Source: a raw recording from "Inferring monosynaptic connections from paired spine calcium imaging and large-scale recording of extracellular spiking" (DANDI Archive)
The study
The authors grow neurons from embryonic rat cortex on high-density microelectrode arrays of 26,400 electrodes. They image calcium in dendrites and their spines while about 1,000 electrodes record spiking across the network, and ask whether the neuron that drives a given spine can be identified by matching the spine's calcium signal to the recorded spike trains.

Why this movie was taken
It is one of many paired recordings, collected to give spine and dendritic-shaft calcium traces alongside network spiking. This one is from Wistar rat culture 2763, with spontaneous activity and no stimulus or drug recorded. A fluorescent calcium indicator (not named) brightens when calcium rises. One grey panel shows the whole field in a single spinning-disk confocal plane; the faint regular grid is the chip's electrodes. Imaging ran at 9.8 frames/s. The clip is an excerpt (raw frames 176-715 of 1200), with 3 raw frames averaged per movie frame (about 0.31 s apart), covering 0 to 54.92 s in 180 frames. Pixels are binned 2x2; contrast is fixed, gamma 0.6; motion and bleaching are not corrected. Scale is not recorded. Electrodes simultaneously recorded 55 sorted units, not necessarily the cells in view.

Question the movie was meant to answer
Does calcium change in the cell bodies, dendrites or spines in view during spontaneous activity, and if so, where and when?

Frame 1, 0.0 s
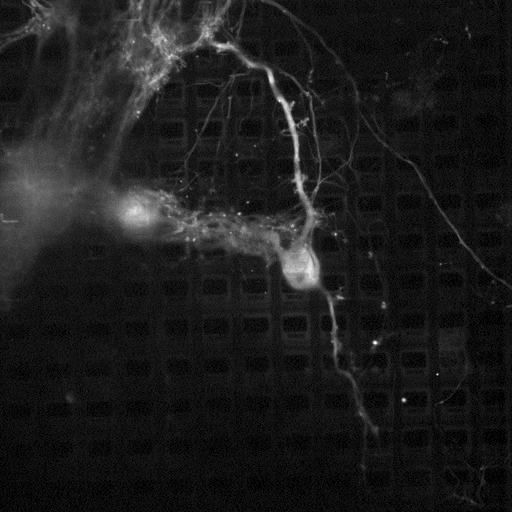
These are rat cortical neurons wired into a spontaneously active network on an electrode array. The best-resolved cell has a rounded soma, a thick dendrite bearing short spine-like protrusions that climbs to a tangle of neurites, and a thinner process leaving the opposite pole. A bundle of fine neurites runs from beside this soma to a second, blurred cell body, next to a broad haze that is probably clustered cells above or below the confocal plane. The long, smooth, thin fibre crossing open substrate could be an axon, but shape alone cannot prove it.

In such neurons, glutamate released onto a spine opens NMDA receptors and lets calcium into that spine, while somatic spikes and their back-propagation open voltage-gated channels and raise calcium through soma and dendrites together. Extent and timing therefore help separate local synaptic input from cell-wide firing, and the recorded spike trains may identify the presynaptic partner.

At this moment the soma, main dendrite and second cell body are brightest, but one frame cannot show whether they are active: indicator level, cell thickness and focus set brightness as much as calcium does. This frame is the reference for later changes, not necessarily a resting baseline.

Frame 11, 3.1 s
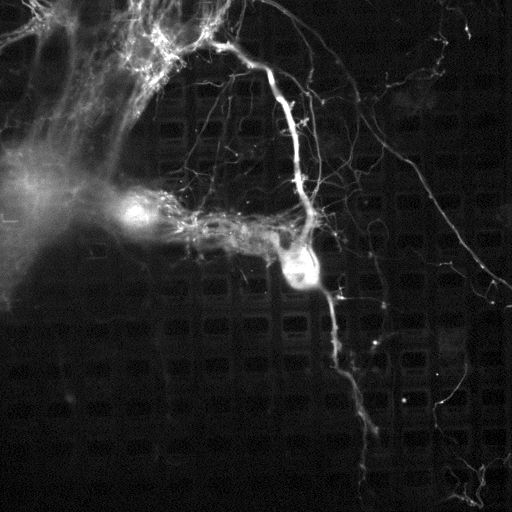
The network fires two bursts, and calcium rises throughout nearly every neuron in view. The first surge is already high by 0.6 s, fades gradually to a low at about 2.5 s, and a second has risen by 3.1 s. Soma, main dendrite, second cell body, neurite bundle and out-of-focus cluster brighten together, with no visible order at this frame rate. Thin, branching fibres that were almost invisible at first, probably axons, light up too. Isolated bright specks stay constant, so a change in illumination or focus is unlikely.

Calcium entry this widespread fits spike bursts opening voltage-gated channels in soma, dendrites and axons, probably recruited by recurrent excitation as in other cortical cultures. The fast rise and slower fall fit rapid entry followed by pumping and buffering, blurred by indicator kinetics. Spines brighten with their shaft, so local synaptic input cannot be separated from cell-wide firing here. The opening frame was close to a trough between events.

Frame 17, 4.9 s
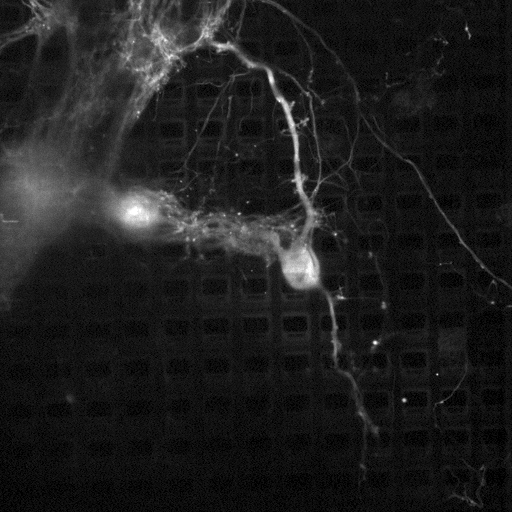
Part of the network fires a third time before falling quiet, so the second burst is followed by another, less complete one. Soma, main dendrite, neurite bundle and out-of-focus cluster stay high until about 3.7 s and dip at 4.0 s. At 4.3 s calcium jumps again in the bundle, the tangle, the cluster and the second cell body, to roughly 40 to 60 percent of a shared-burst rise. The in-focus soma merely stops falling and its dendrite rises only slightly. The same network that fires as a whole can therefore also fire in part, within a second or so of a shared burst.

By 4.9 s these neurons are clearing their calcium. The bundle and the thin, probably axonal branches lose most of their signal, probably because a high surface-to-volume ratio helps pumps empty them quickly.

The second cell body stays bright while the in-focus soma has clearly faded. It took a strong part in the third burst and the in-focus soma did not, which explains much of the difference; its centre is at the display limit, so its true peak is unknown.

Spines fade with their parent dendrite and none stays bright alone.

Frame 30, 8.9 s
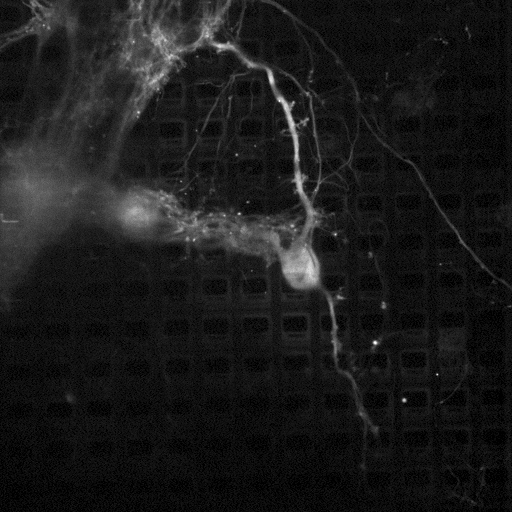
The network stays largely silent and its neurons finish returning toward rest, with the second cell body the last to arrive. Its bright centre fades smoothly, fastest until about 6.7 s, then levels off from about 7.7 s. Most of its excess brightness was therefore raised calcium, not simply a higher indicator level as I allowed earlier.

The in-focus soma also loses the last third of its rise over these seconds, while its main dendrite had largely recovered already. Both cell bodies decay with nearly the same time constant, close to 1 s. The second cell body therefore finishes later mainly because it took part in the third burst and started from a higher level, not because it removes calcium more slowly. Dendrite and bundle had fallen faster, as expected for thinner compartments, although indicator kinetics set part of every decay.

The remaining signal in the thin branches far from the soma sinks further, while isolated specks hold steady. No spine brightens alone, so the last frames are a better resting reference than the opening one.

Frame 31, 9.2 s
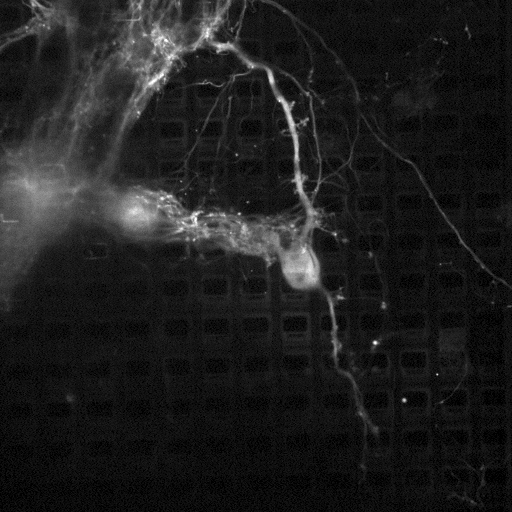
Part of the network fires again after about 5 s of quiet, and this time the neurons are not all recruited together. Calcium jumps within one frame in many fine neurites of the bundle, in the tangle and its descending strands, and in the out-of-focus cluster; the second cell body brightens by about a third of its shared-burst rise. The in-focus soma and its main dendrite rise by only about 5 percent of theirs. One short wavy process near the dendrite responds more strongly than in the shared bursts while a neighbouring branch hardly does, and isolated specks hold steady, so a shift in illumination or focus is unlikely.

The active fibres probably belong mostly to other neurons, and many may be axons. Their small volume lets a few spikes raise calcium quickly.

A small protrusion on the process at the opposite pole, with a short streak crossing that process, brightens clearly while the shaft just beside it stays level. This is a local signal: either a spine receiving input from these fibres, or an active axon or bouton lying against the process. One plane cannot separate the two.

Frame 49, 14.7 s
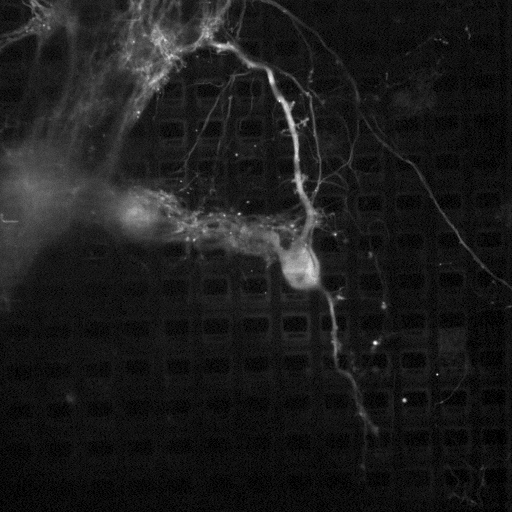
The partial event ends without spreading, and the cells in view stay almost silent for about 5 s. The bundle's fine neurites, the strands below the tangle and the short wavy process lose most of their extra calcium by 10.1 s. The out-of-focus cluster lags a little and the second cell body sinks gently over a few seconds.

The silence is not complete. Near 12.9 s a few small spots in the strands below the tangle brighten slightly for a frame or two, at about the time the electrodes register a modest peak of 96 spikes in the culture. Most of that firing probably came from cells outside this view or plane.

The in-focus soma, main dendrite and spines hold steady throughout, so the partial event did not go on to recruit this cell. A single spike, or synaptic input too weak to raise spine calcium visibly, could still escape detection.

The fibres' quick recovery fits a brief spike train and a small calcium load, cleared rapidly from thin processes. Excitation probably failed to reach the level needed for a wider burst, perhaps because of inhibition or synapses still depressed after the earlier bursts, neither of which is visible here.

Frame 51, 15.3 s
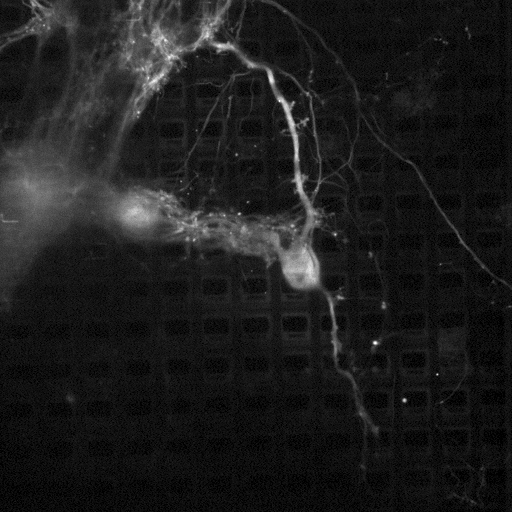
An overlapping part of the network fires again, about 6 s after the previous partial event, and again largely leaves out the well-resolved neuron. By 15.0 s calcium has jumped in the bundle's fine neurites, the tangle and its descending strands, the out-of-focus cluster and the second cell body, with no visible order among them. The mix differs from last time: the strands and second cell body respond more, the short wavy process much less, so different fibres join from event to event.

By 15.3 s the neurites have lost about three-quarters of the bundle's rise, while the second cell body keeps more than half of its own, as expected if thin processes clear calcium faster than a soma.

The in-focus soma and main dendrite rise by only about 5 percent of a shared-burst response, and its spines show no clear signal of their own. Their repeated near-absence suggests that a connected subgroup fires together without driving this cell strongly, although weak input or a single spike could be missed.

Synaptic depression left by the opening bursts now seems a weaker explanation for the failure to spread, since roughly 11 s have passed. Sparse connections, inhibition or too few initiating neurons remain possible.

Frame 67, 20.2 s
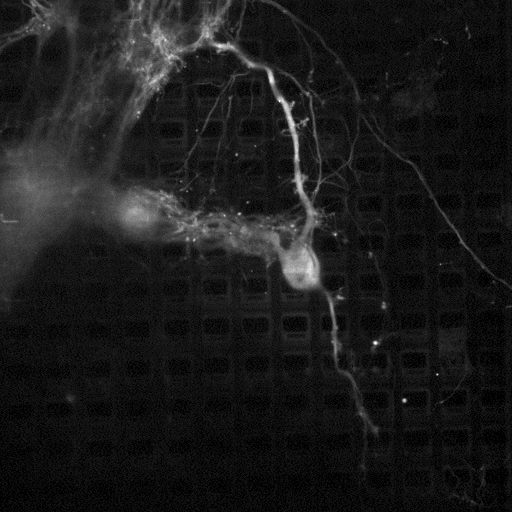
The second partial event also dies out without spreading, and the neurons clear its calcium over the next few seconds. The strands below the tangle and the bundle's neurites have lost most of what remained by about 16.3 s. The second cell body and the out-of-focus cluster dim more gradually, until roughly 18 to 19 s, and then change little.

One faint event interrupts this: near 17.2 s the same small spots in the strands below the tangle that flickered at 12.9 s brighten slightly, together with a trace in the bundle, close to a minor peak of 75 spikes on the electrodes. The second cell body does not take part.

That cell's gradual recovery after a small event shows that its slow tail does not need an unusually large calcium load. Its decay resembles that of the well-resolved soma after the opening bursts, so slow clearance from a large cell body, blurred by indicator kinetics, is enough to explain it.

The in-focus soma, main dendrite and spines stay near their resting level, so no delayed recruitment follows. Calcium this steady rules out a visible burst in this cell, but not single spikes or weak synaptic input.

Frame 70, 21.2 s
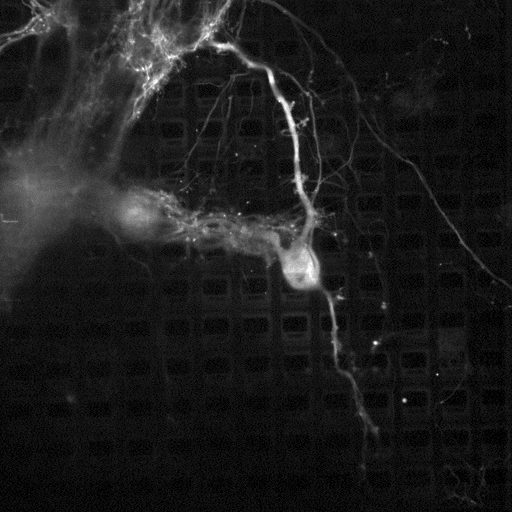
The well-resolved neuron now fires, its first large response since the opening bursts, while the second cell body brightens by only about a fifth of its shared-burst rise. Calcium climbs in its main dendrite, soma and opposite process by 20.6 s and peaks at 20.9 s. Dendrite and soma have clearly fallen by 21.2 s. The peak reaches about three-quarters of a shared-burst response in soma and dendrite, though shared bursts clip at the display limit and are really larger. A rise built over two frames across the whole cell fits a short spike train propagating back into the dendrite. This shows the cell could report activity, so its near-silence in both partial events was probably real.

The bundle and out-of-focus cluster also rise weakly, and the culture fires about as much as in the earlier partial events, so this is another subset of the network and not one cell alone. Fine branches below the tangle rise slightly at 20.6 s, jump most at 20.9 s and remain bright as the dendrite fades, and a thin, probably axonal fibre beneath the second cell body appears. One frame of lag cannot show that this cell drove them. Spines rise with their shaft, so local synaptic input remains unresolved.

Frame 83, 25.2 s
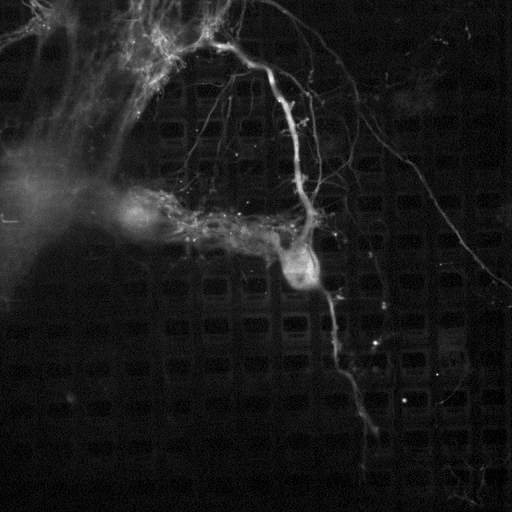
The well-resolved neuron's brief firing ends without a second spike burst, and the cell returns toward rest. Its main dendrite loses most of the extra calcium within about half a second of the peak and nearly all by 22.4 s; the soma follows more slowly, and both then stay nearly level. This recovery is faster than after the opening bursts, supporting the smaller calcium load I proposed.

The fine branches below the tangle, still bright when the dendrite was already falling, lose most of their rise by 21.8 s. The thin, probably axonal fibre beneath the second cell body fades almost out of sight. Their quick recovery fits a short spike train cleared from thin processes.

The second cell body loses its small rise and shows no delayed one, so the neuron's firing did not go on to recruit it strongly. With the earlier partial events, this suggests that different subsets of the network fire at different times between shared bursts. Spines fade with their shaft, and none brightens alone.

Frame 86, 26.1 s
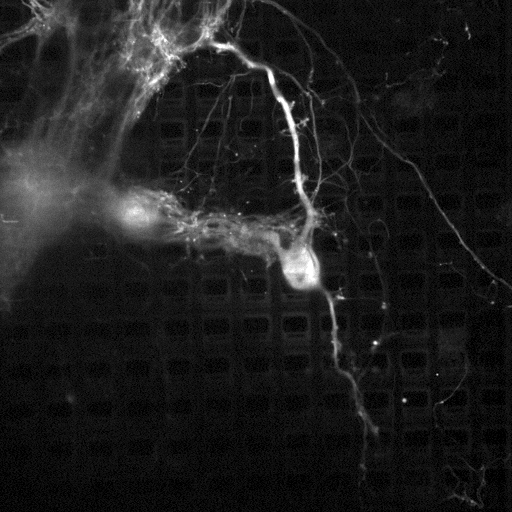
The whole network fires together again, its first shared burst since the opening ones about 22 s ago. By 25.5 s calcium has jumped in the well-resolved neuron's soma, main dendrite and opposite process, as well as in the bundle, tangle, out-of-focus cluster and second cell body, with no resolvable order. Thin, probably axonal fibres far from the soma reappear too, including a branched arbor. The two groups that had been firing separately are thus recruited at once, probably because recurrent excitation spread this time; the frames do not show where it began.

The bundle's neurites are already fading by 25.8 s, while both cell bodies are still brightening or near their peak, consistent with slower calcium dynamics in larger compartments. The distal arbor also peaks at 25.8 s, so its fibres probably kept firing slightly longer or later than the bundle. Most structures have dimmed by 26.1 s, when bundle and arbor each keep only about a third of their rise, suggesting a brief burst. The spines rise with their shaft, so this cell-wide signal would mask any local synaptic input.

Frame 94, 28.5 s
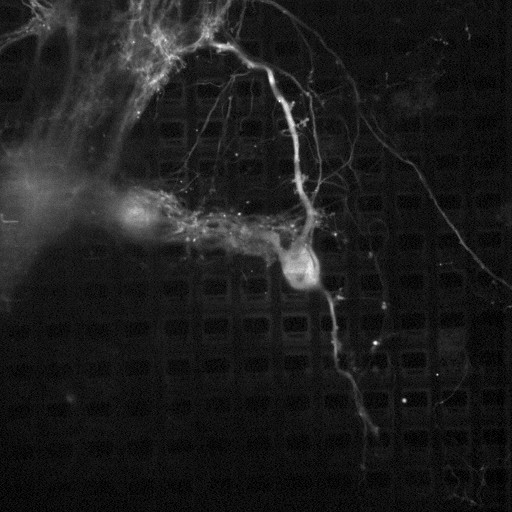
The shared burst ends without a second one yet, and neurons across the field clear its calcium together. The well-resolved neuron's soma, main dendrite and opposite process fall steadily, losing much of their rise by about 27.3 s and more slowly afterwards. The bundle, tangle and out-of-focus cluster dim alongside them, and no structure rises again.

The second cell body dims at least as fast as the well-resolved soma, and has lost most of its central excess by 28.2 s. After a burst that both cells shared, they recover alike. This supports the view that its late recovery after the opening bursts reflected its part in the third of them and not weaker calcium extrusion.

The distal arbor and other thin, probably axonal fibres sink close to the background at much the same pace as the bundle, as expected if their spiking has stopped and pumps are restoring resting calcium. Spines fade with their shaft and none stays bright alone, so this interval gives no sign of isolated synaptic input.

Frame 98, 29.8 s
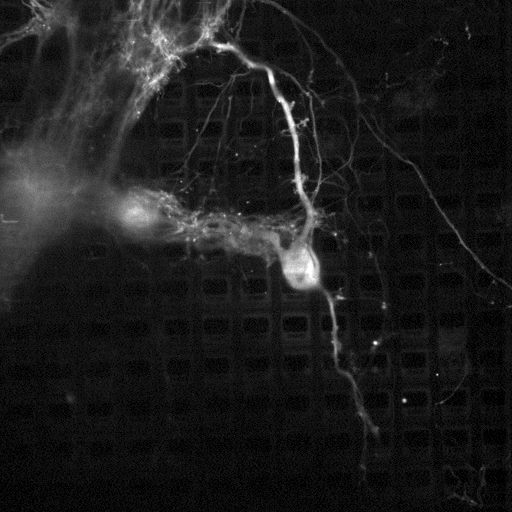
The whole network bursts again, about 3.3 s after the last shared burst. Calcium jumps within one frame, by 28.8 s, in the well-resolved neuron's soma, main dendrite and opposite process, and in the bundle, tangle, out-of-focus cluster, second cell body and distal arbor, with no resolvable order. As in the opening seconds, when one burst was followed about 2 s later by a longer cluster, shared firing recurs within seconds after a much longer gap. Excitability therefore probably stays high after a first burst, and any synaptic depression is not enough to prevent another within this time. In other cortical cultures network spikes likewise come in series separated by long silences, modelled as facilitation opposed by synaptic depression and slower cellular adaptation (PMC3795681).

The bundle and tangle are already dimming at 29.1 s and are close to their pre-burst level by 29.8 s, as is the distal, probably axonal arbor, while both cell bodies stay raised. Such a rapid decline fits a brief spike train. Spines brighten and fade with the dendrite, whose shaft reaches the display limit, so local synaptic input remains hidden.

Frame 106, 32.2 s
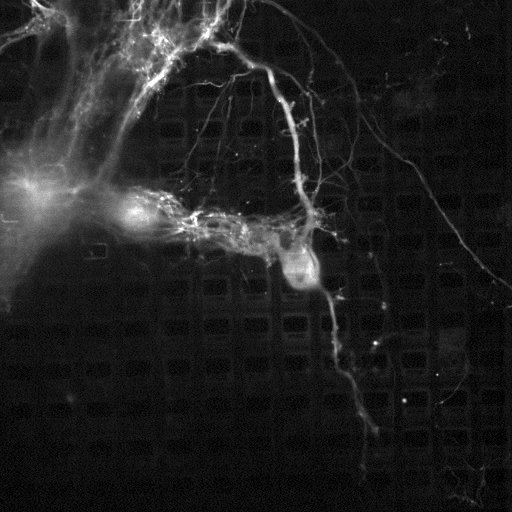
The network drops back from shared bursting to partial events. Part of it fires twice about 1.5 s apart, much closer together than the earlier partial events, which were about 6 s apart. Calcium starts to rise at 30.4 s and peaks at 30.7 s in the bundle, the strand below the tangle, the short wavy process, the out-of-focus cluster and the second cell body, which reaches about three-quarters of its shared-burst rise. The neurites lose most of it by 31.0 s, while the cell body dims more slowly, as before.

The well-resolved neuron joins weakly: soma, dendrite and opposite process all rise on top of the last burst's decay, by roughly a fifth of a shared response. A small rise spread over the whole cell fits one or a few spikes.

At 32.2 s the bundle, strands, cluster and wavy process jump again. The second cell body rises less, by a little under half its shared-burst response, and the well-resolved neuron hardly at all. The protrusion on its opposite process that lit at 9.2 s brightens again while the shaft beside it stays nearly level, as does a second one nearer the soma. The same contact, whether spine or axonal bouton, thus recurs with the subgroup's firing.

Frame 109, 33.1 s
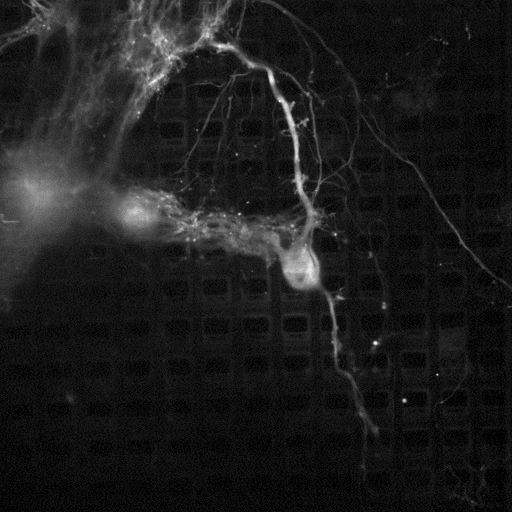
The partial event ends without spreading, and its neurites clear their calcium in less than a second. The bundle beside the second cell body, the strands below the tangle and the short wavy process are brightest at 32.2 s. They have begun to fade by 32.5 s and lost much of their rise by 32.8 s, as expected if a short spike train stops and pumps empty thin processes. The out-of-focus cluster is the exception: it is still slightly brighter at 32.5 s, so some of its cells probably fired later or longer, and it keeps a broad glow at 33.1 s.

The second cell body never climbs further and falls from 32.2 s onward. Its peak was therefore already reached then, a little under half a shared-burst rise, so it fired in this event but less than in a shared burst.

The well-resolved neuron's soma and dendrite drift slightly downward and no recruitment follows. Even a strong subgroup event soon after a shared burst did not visibly drive this cell to fire, and its protrusions dim without a new local signal.

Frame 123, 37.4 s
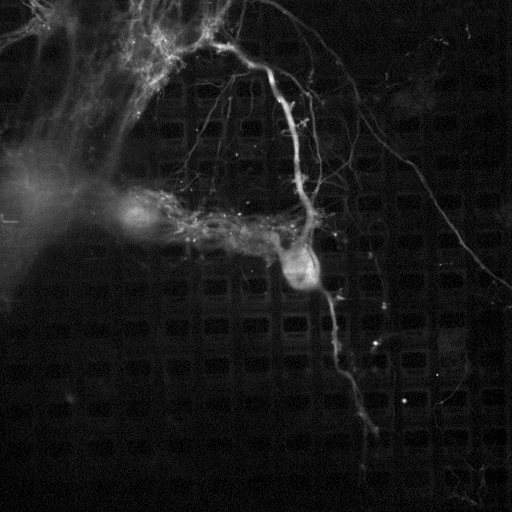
The partly independent subgroup fires once more, about 3 s after its last event, and the rest of the network again does not join. Until 34.9 s the out-of-focus cluster and second cell body are still slowly clearing calcium from that event. By 35.3 s calcium has jumped in the bundle's fine neurites, the tangle, the strand below it and the short wavy process. By 35.9 s these fibres have lost most of the rise, fitting a brief spike train.

This is a smaller event: bundle and cluster reach about a third of a shared-burst rise and the second cell body about a quarter, some of which may be out-of-focus light from neighbours. That cell's part in these events therefore varies, from about three-quarters at 30.7 s to a quarter now, while the same fibres recur.

The well-resolved neuron's soma and main dendrite stay level, yet the protrusion on its opposite process brightens for the third time with no change in the adjacent shaft. It appears in step with the bundle's fibres, so it probably marks a spine or a bouton in contact with this active subgroup, too weak an input to make the cell fire.

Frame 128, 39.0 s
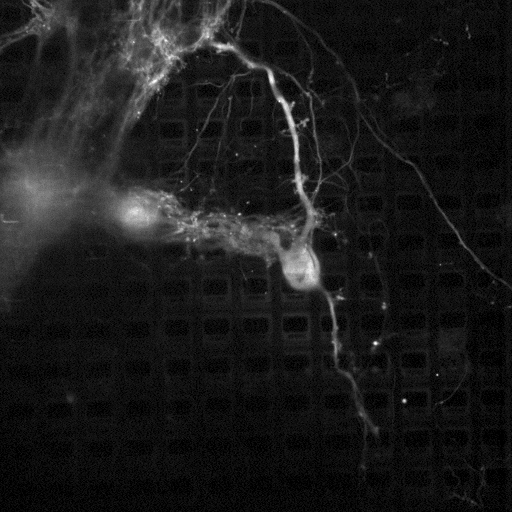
The subgroup fires again, about 2.5 s after its last event, and this time most of the field joins. By 37.7 s calcium has jumped in the bundle's fine neurites, the tangle, the strand below it, the out-of-focus cluster and the second cell body to between about 70 and 115 percent of a shared-burst rise. The well-resolved neuron also fires: soma and main dendrite reach about half their shared-burst response and the opposite process rises too, then all fall quickly. Only the distal arbor stays weak. This is therefore an intermediate event, neither confined to the subgroup nor complete, and it shows that recruitment is graded.

A smaller second event follows within a second. Between 38.4 and 38.7 s the bundle, strands and second cell body stop falling or turn up, and the cluster and wavy process rise, as the electrodes register another peak of 195 spikes near 38.3 s. The well-resolved neuron's soma and dendrite keep decaying through it, so the subgroup again fires without this cell. A protrusion on its opposite process briefly brightens against that falling shaft, another local signal from a spine or adjoining bouton.

At 39.0 s the fibres have lost most of their rise while the second cell body stays raised.

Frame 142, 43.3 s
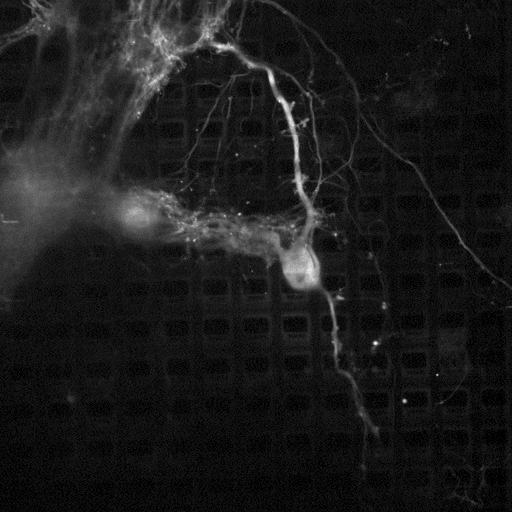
The subgroup's paired event ends without spreading, and its neurons clear the remaining calcium with no new event evident. The strand below the tangle and the bundle's fine neurites lose most of what was left by about 40.5 s. The second cell body and out-of-focus cluster sink more gradually and change little after about 41.7 s, so this soma again takes several seconds to recover from a strong response, as expected for pumps emptying a larger volume.

The well-resolved neuron's soma, main dendrite and opposite process have already lost most of the calcium from their half-sized response and stay nearly level. Its firing at 37.7 s therefore led to no further burst in this cell, and no spine brightens alone.

Nearly 5 s have now passed since the subgroup last fired, longer than the gaps of about 1 to 3 s since 30.7 s and approaching the earlier 6 s gap. The excitability I proposed stayed high after the shared bursts may be waning, but one longer gap could also be chance.

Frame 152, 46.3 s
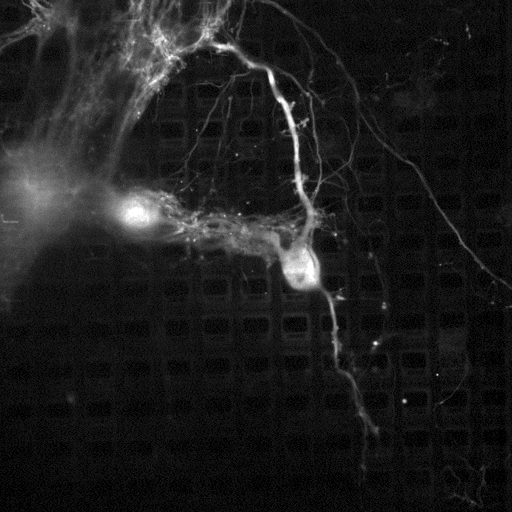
The whole network bursts together twice, about 2.1 s apart and about 15 s after the last complete shared burst. By 43.6 s calcium has jumped in the well-resolved neuron's soma, main dendrite and opposite process, and in the tangle, bundle, out-of-focus cluster, second cell body and distal arbor. All fade substantially by 44.8 s. The second burst builds over two frames: at 45.4 s soma, dendrite, tangle and bundle have all already risen clearly, and at 45.7 s they peak, with the second cell body driven to the display limit and the distal, probably axonal arbor lit again. No structure clearly leads, so the frames do not show where it began.

By 46.3 s the neurites have lost most of their rise while both cell bodies keep about half of theirs, again fitting slower clearance from a soma. Shared bursts have now recurred within about 2 to 3 s on three occasions, probably because recurrent excitation outlasts the first. The preceding pause therefore need not mean waning excitability, as I suggested; it may have let synapses recover. Spines follow their shaft, so local input remains hidden.

